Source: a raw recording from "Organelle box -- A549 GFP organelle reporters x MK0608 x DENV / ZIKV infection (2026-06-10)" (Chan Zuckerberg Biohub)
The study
Live A549 human lung adenocarcinoma cells, each well carrying one GFP organelle marker and one mCherry virus reporter, were filmed with or without dengue or Zika virus, and with MK-0608 (an inhibitor of viral genome replication) or its solvent DMSO.

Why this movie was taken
It is one field of the uninfected, drug-treated control (MK-0608, 30 µM); the same marker was filmed uninfected with DMSO and Zika-infected with either treatment. Top left: GFP-TOMM20 (mitochondrial outer membrane), a maximum projection that may not span the whole cell depth. Top right: label-free phase, one plane. Bottom left: mCherry pAL17, a Zika translocation sensor; from general knowledge, such sensors sit in the endoplasmic reticulum and move to the nucleus when cut by viral protease. Bottom right: merge, GFP green, mCherry magenta. Spinning-disk confocal, 0.352 µm per pixel. Only 4 frames, at 0, 6, 12 and 18 h after the first frame; cells can move, divide or detach unseen between them. Fixed contrast, gamma 0.7; the brightest parts can saturate. Bleaching, drift and focus are uncorrected. Fields of a well may overlap.

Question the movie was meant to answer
In uninfected cells given MK-0608, do the mitochondrial network, the sensor's distribution, and cell number and shape change over 18 h, and if so how?

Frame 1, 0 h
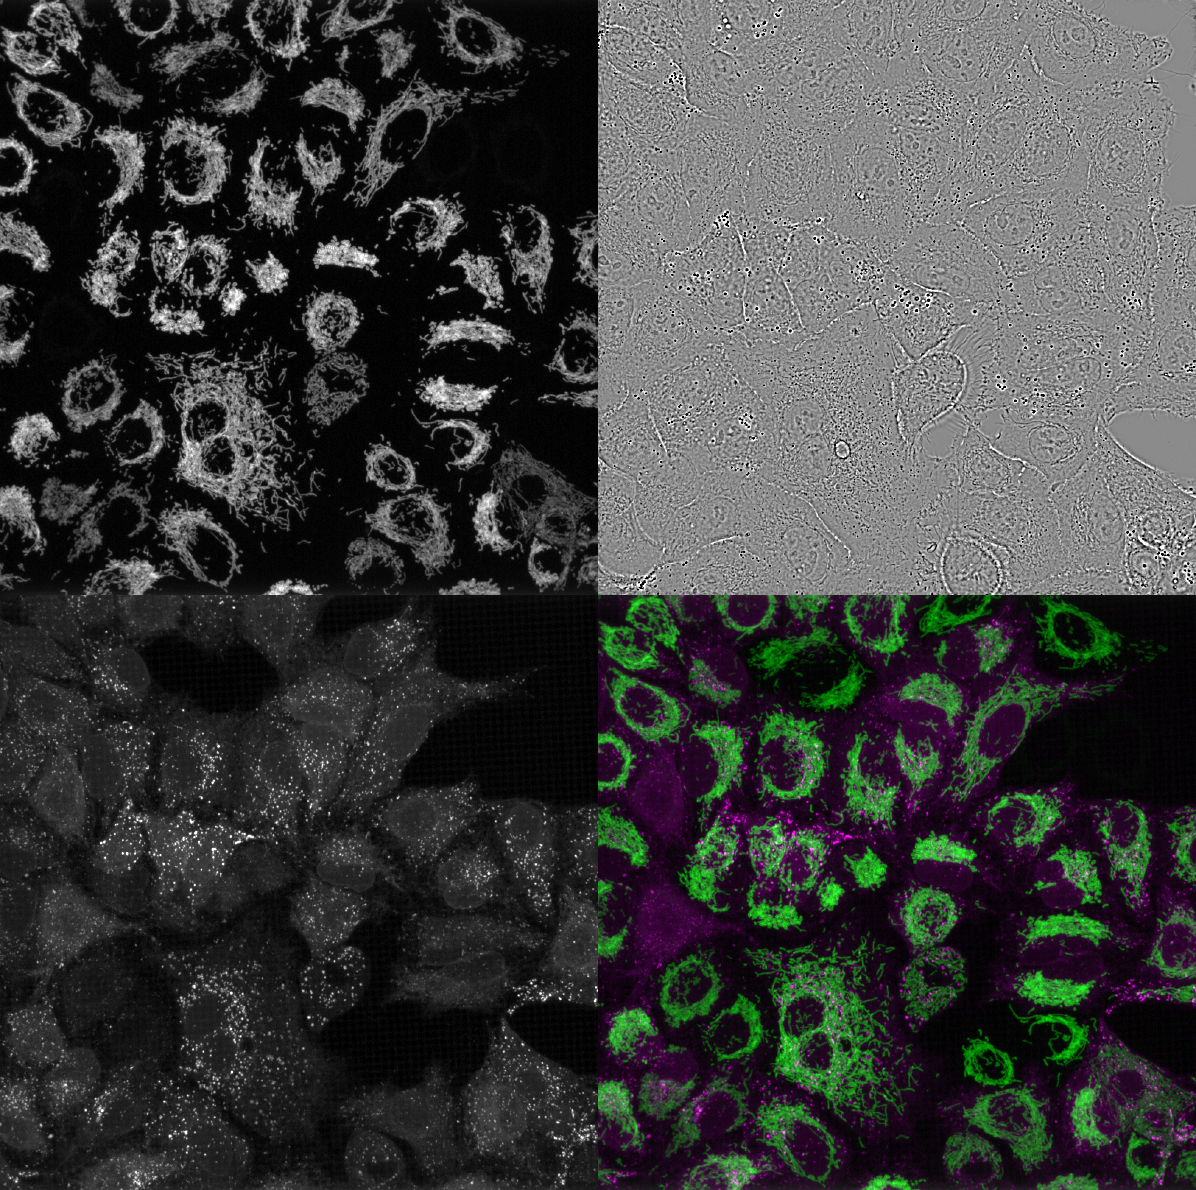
These A549 cells, an epithelial lung cancer line, form a nearly confluent sheet with a few cell-free gaps. Their mitochondria fuse, divide and travel along microtubules, and TOMM20 in the outer membrane reports where they lie and how they are shaped, but not whether they respire. The sensor should stay outside the nucleus without viral protease. MK-0608 is an adenosine analogue (7-deaza-2'-C-methyladenosine) aimed at the viral RNA polymerase; related 2'-C-methyl nucleotides are also used in vitro by the mitochondrial RNA polymerase [PMC3499576], so this control tests whether the drug alone disturbs mitochondria, sensor or growth.

The sheet is proliferating. Two cells, one beside the central gap and one at the lower edge, have rounded up and show no nuclear outline; instead a clear central zone excludes both mitochondria and sensor, as a spindle with its chromosomes would, so they are probably in mitosis. The retraction fibres around the first are then traces of mitotic rounding. Their mitochondria are short tubules pushed to the periphery.

Most other cells gather tubular mitochondria into rings or crescents around the nucleus, packed too densely in places to separate single tubules. One very large, spread cell has two touching nuclei, a single vacuole beside them and long separate tubules, so fragmentation is not widespread. TOMM20 level varies, and a few cells barely express it. Two facing mitochondrial bands may belong to recently divided sisters.

The sensor is diffuse with faint nuclear rims, as expected of endoplasmic reticulum, and bright cytoplasmic puncta, possibly lysosomes or aggregates. Most nuclei are dimmer than their cytoplasm and a few about equal it, which is the background for judging translocation.

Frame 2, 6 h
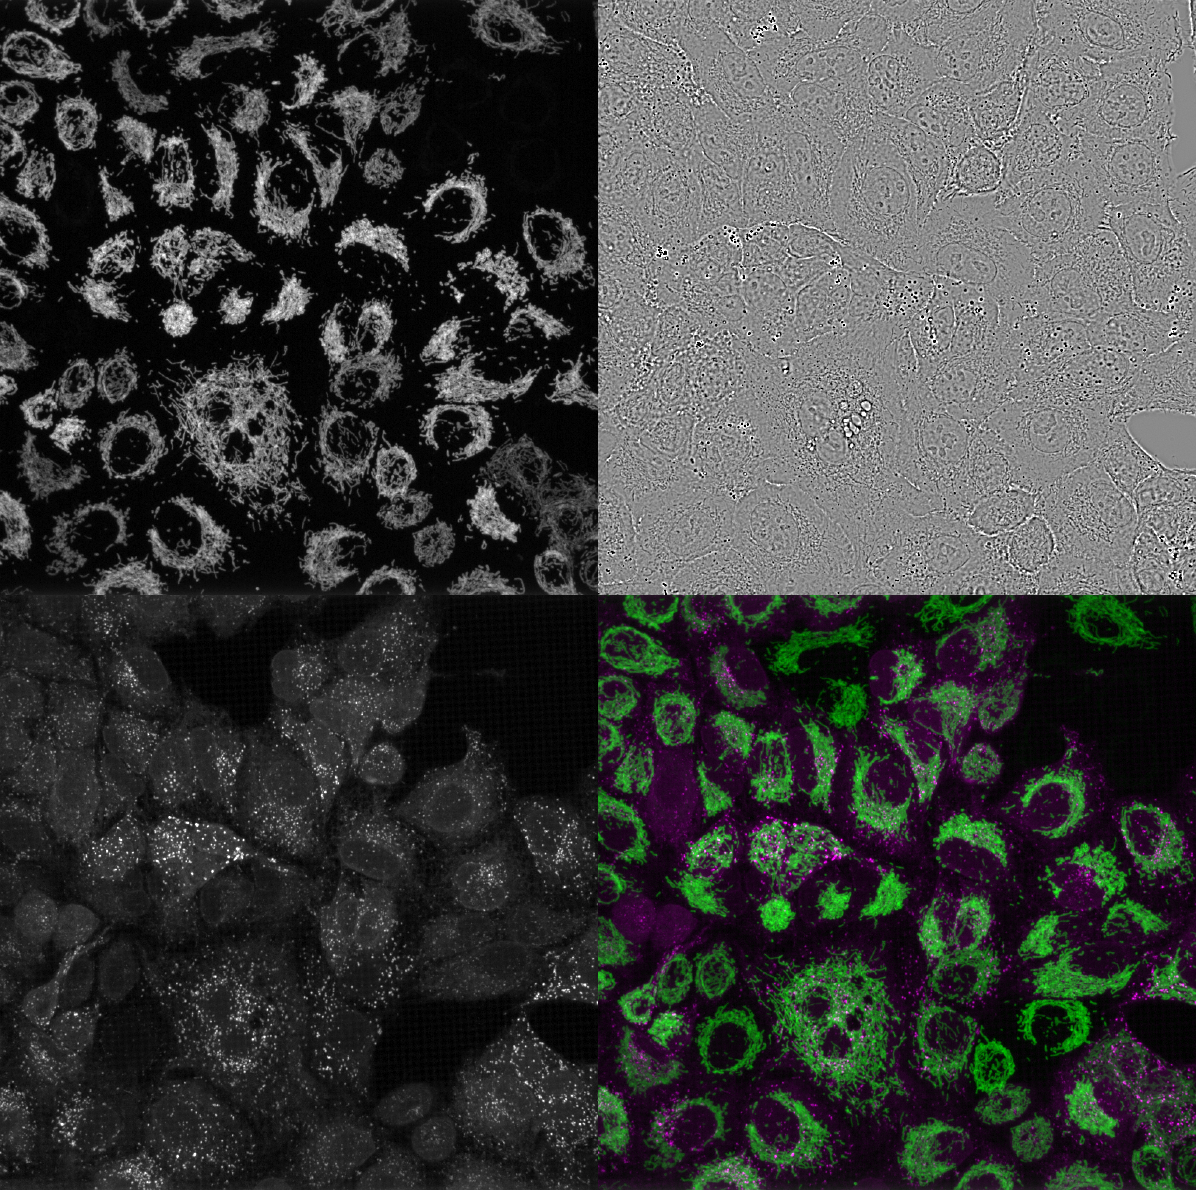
The sheet grows by division as well as spreading under the drug. The fibre-edged round cell is gone, and two flat cells with the same dim TOMM20 and sparse bright sensor puncta lie where it stood and across the closed central gap, almost certainly its daughters. The round cell at the lower edge is likewise replaced by two adjoining, still raised cells. At least four other single cells now have a close pair in their place, including a sensor-poor cell, a sensor-bright cell with almost no TOMM20, and a long cell of the upper centre that has become two small cells, one still rounded. The splits themselves fell between frames. Cells also narrow the gaps at the edge, the right one by about a third.

Most mitochondria remain tubular, with rings and crescents redrawn as cells move, so six hours brings no general fragmentation. One cell toward the right is an exception, with short, swollen-looking mitochondria. Its mitochondria were already short and coarse at 0 h, though packed tighter, so this is probably a standing trait exposed as the cell spreads rather than a new response to the drug. In the huge binucleate cell the single vacuole has become a cluster beside the nuclei, where the network has holes; these are probably macropinosomes or swollen endolysosomes displacing mitochondria.

The sensor remains diffuse and punctate, with no sheet-wide shift into nuclei. Newly paired cells look evenly bright, as small, tall cells would when cytoplasm lies over and under the nucleus.

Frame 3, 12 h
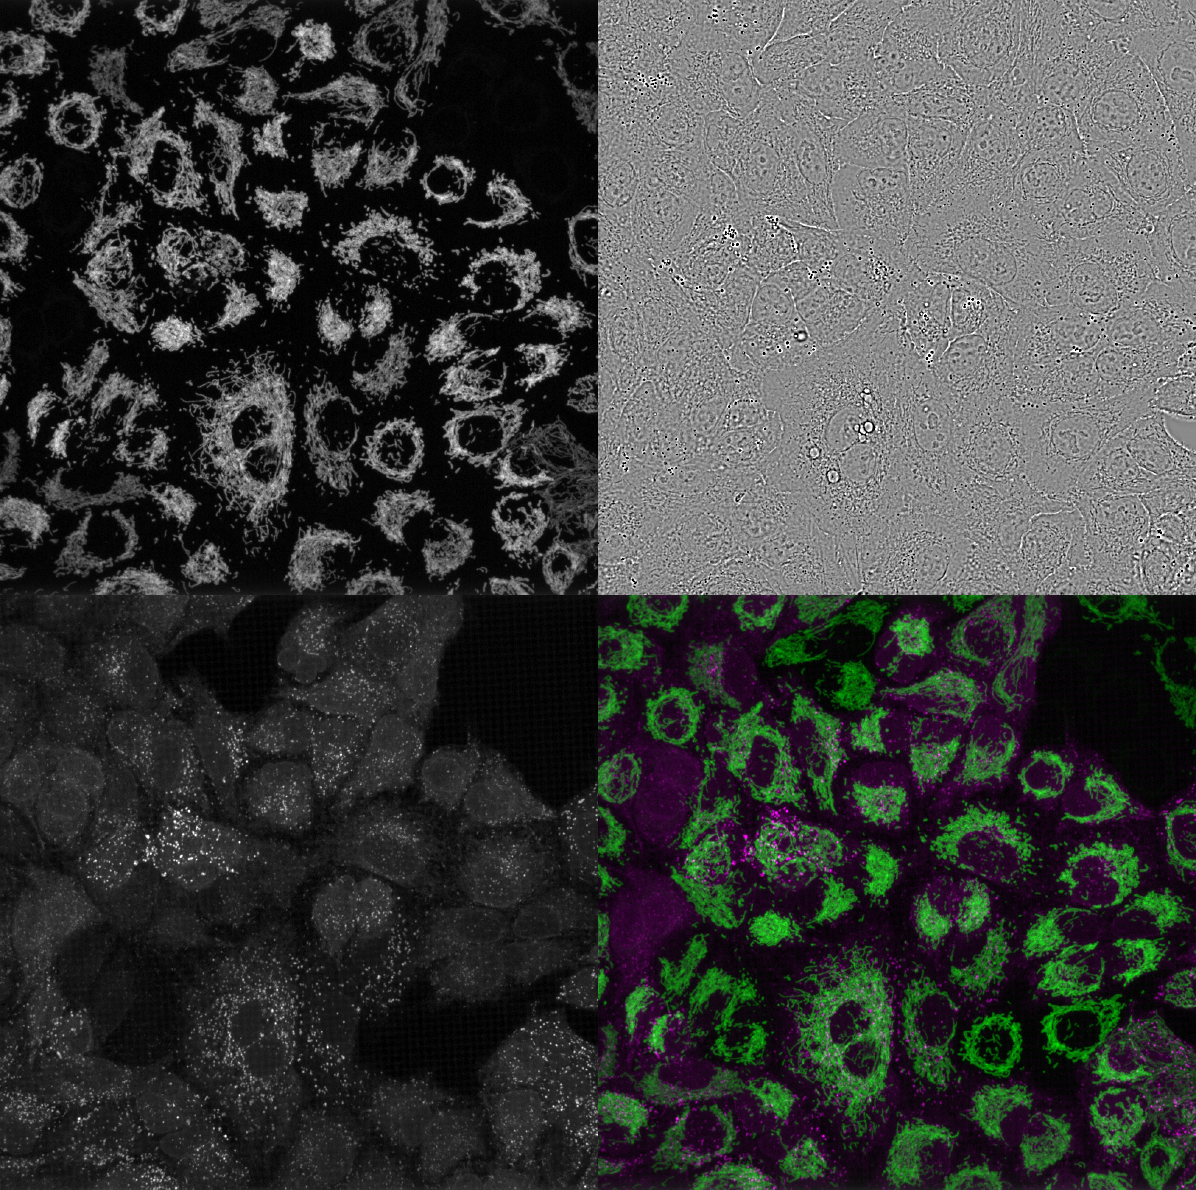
The sheet keeps growing toward confluence under MK-0608: cells have covered the open space at the upper edge, and only about a tenth of the original gap at the right remains. The raised pair near the lower edge has flattened and spread, as daughters do after mitosis. The small round cell of the upper centre has also respread; it was probably one of a pair already divided by 6 h, since the two now match their parent's dim TOMM20, one flat in the same place and one stretched along the edge of the group. New pairs have replaced single cells nearby, and the two facing-band cells seen at the start have become four by stepwise division.

Not every nucleus is regular. At the upper centre one cell's nucleus, only slightly indented before, is now split into several rounded lobes beside a compact mitochondrial mass; a faulty mitosis or forces on the nuclear envelope could cause this, and one cell cannot implicate the drug.

Most mitochondria remain tubular. The cell with swollen mitochondria keeps them short and coarse in a crescent around its nucleus, so no recovery is evident, and a neighbour's compact crescent has loosened to reveal short pieces too. Fragmentation is still local to these two cells. In the binucleate cell most vacuoles have cleared, leaving a few large ones, through fusion, shrinkage or emptying; its network has begun to shift to the other side of the nuclei.

The sensor stays diffuse and punctate, with no general nuclear shift.

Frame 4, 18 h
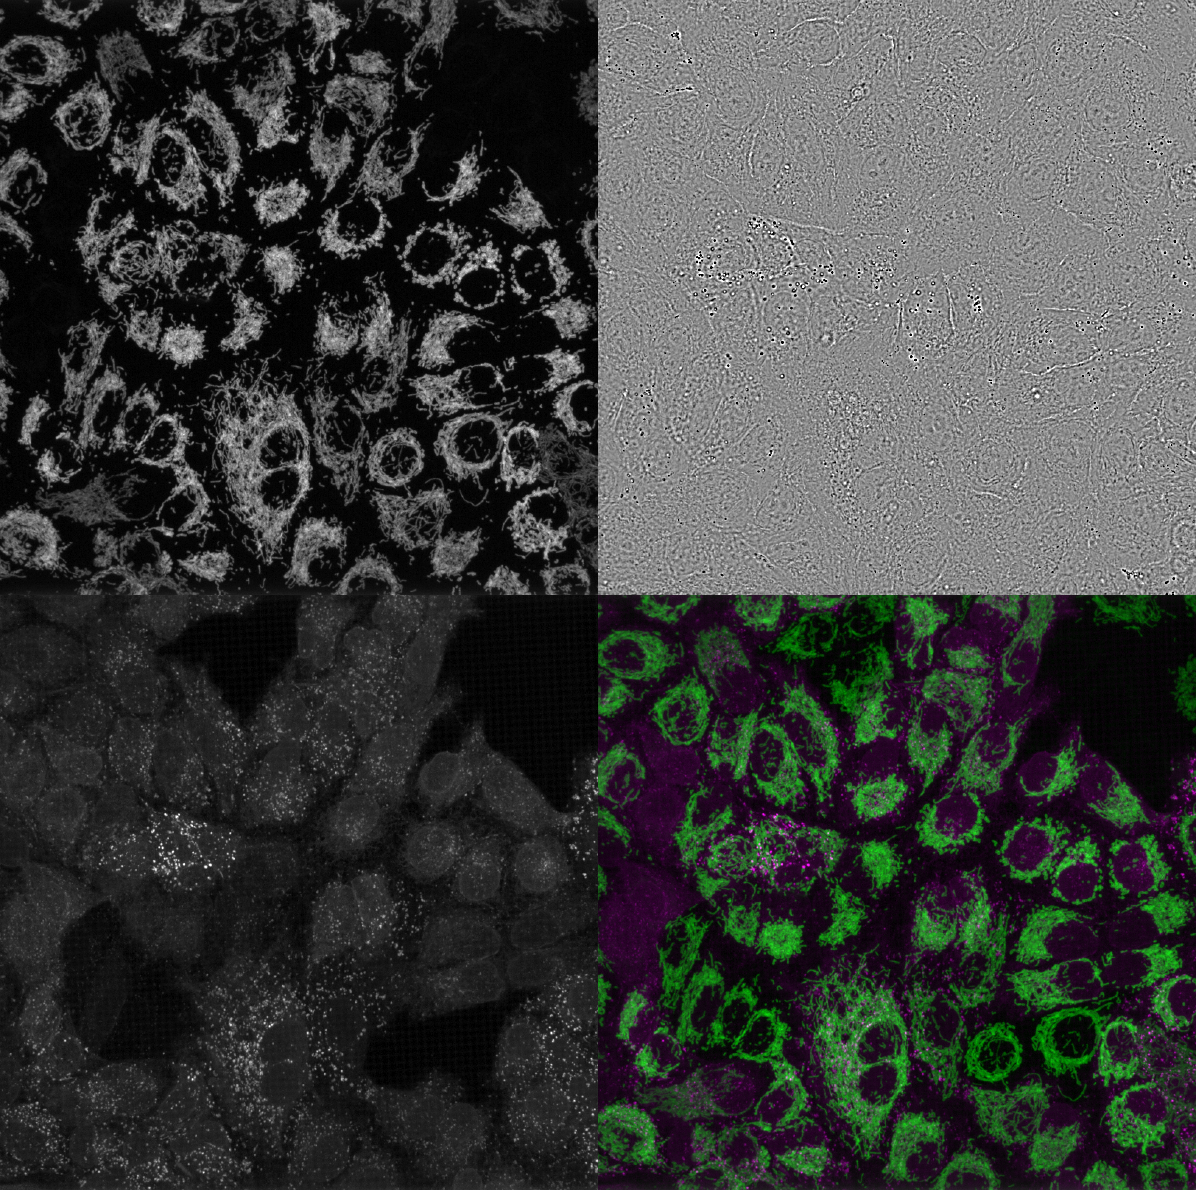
The sheet has become confluent, with the last gap at the right edge covered. The dark patches in the sensor image are occupied by cells that barely express it. Growth probably continues under MK-0608: where two cells with short mitochondria lay toward the right, four smaller cells now sit. Two unseen divisions could explain this, though migration could too.

All four seem to carry short, rounded or swollen-looking mitochondria around the nucleus, like the two cells they replace. Mitochondria normally fragment in mitosis and fuse again afterward, but here the presumed parents already had this shape, so a trait inherited within a small group of cells explains it better than incomplete refusion alone. Most other cells keep tubules. The binucleate cell shows no bright vacuoles now, although phase is softer and small holes remain in its network; tubules still ring both nuclei, and the bulk of the network and sensor puncta lies to one side, opposite to where it lay at the start.

The sensor shows no sheet-wide nuclear shift. The nuclei of the small cells stand somewhat above their surroundings, a mild uninfected background in compact cells that could be mistaken for weak translocation. Bright puncta have become fewer across the field, which bleaching, focus or dilution by division could explain. Over 18 h the drug causes no general mitochondrial collapse; subtler effects need the DMSO control.

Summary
A549 cells spread, migrate and divide to fill free surface, while mitochondria are reshaped by fusion, fission and transport along microtubules. At 0 h the nearly confluent sheet held mostly tubular mitochondria in rings or crescents around nuclei, and two rounded cells were probably in mitosis. By 6 h both had been replaced by daughter-like pairs, at least four other single cells had become pairs, and the small central gap had closed. By 12 h cells had covered the upper opening, and by 18 h the last gap at the right edge.

Short, coarse mitochondria marked two neighbouring cells toward the right. In one they were evident from 0 h and conspicuous at 6 h, in the other by 12 h, and four smaller cells there carried them at 18 h, probably the daughters. The large binucleate cell had one vacuole at 0 h, a cluster at 6 h, a few at 12 h and no clear large one at 18 h. The sensor stayed diffuse with cytoplasmic puncta, and bright puncta fell by about 40% over 18 h.

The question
The movie answers partly. Mitochondria moved with their cells but most stayed tubular in all four frames; fragmentation was confined to a small, persistent group. Similar short, swollen mitochondria occur in some cells of an uninfected DMSO field, so this trait does not require MK-0608.

The sensor showed no sheet-wide nuclear shift. The small cells' nuclei at 18 h stood roughly 1.3 to 1.8 times above their perinuclear signal, against 4 to 6 times in the brightest nuclei of a Zika-infected DMSO field. The fall in bright puncta was not seen in two other fields of the same well, so it is not a general drug effect; bleaching, focus or dilution could explain it.

Cell number probably rose, by repeated replacement of single cells with pairs, and cells spread and packed closer without visible widespread loss. Six-hour gaps hide divisions and deaths, and softer phase contrast at 18 h makes borders harder to trace. Whether MK-0608 slows growth remains open: two other fields that began about 16% empty ended at 3% with the drug and near zero with DMSO, but one field each cannot decide it.

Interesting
The cells with the brightest sensor puncta, left of centre, are also rich in phase-dense granules from 0 to 18 h. The sensor may accumulate in lysosomes or in lamellar bodies, which A549 cells can make. The two features share these cells, but individual puncta and granules coincide little more often than chance except at 18 h, so a common organelle is a guess; LysoTracker or LAMP1 and ABCA3 staining would test it.

Patches of cells remain almost sensor-negative throughout. Toward the upper right several are also dim for TOMM20, whereas cells in the lower patch express TOMM20 well, and a few sensor-bright cells at the left lack TOMM20. This suggests clonal silencing or loss of separate transgenes; sensor-negative cells could not report infection. The pattern is clear, the cause uncertain. Sorting the cells, then measuring transgene copies and promoter methylation, would help.

The binucleate cell's nuclei stayed about 16 µm apart, centre to centre, while the bulk of its mitochondria passed from one side of them to the other, some 4 µm off at 0 h and 7 to 8 µm off on the opposite side at 18 h. Rotation or migration of the cell, or centrosome repositioning, could do this, but it is one cell. Faster imaging with tubulin and centrosome labels would test it.

One cell at the upper centre went from a slightly indented nucleus at 6 h to a many-lobed one at 12 h and a split-looking one at 18 h. A mitotic error is one explanation, and a lobed nucleus also appears with DMSO, so the drug need not be involved. Following chromatin through division would tell.

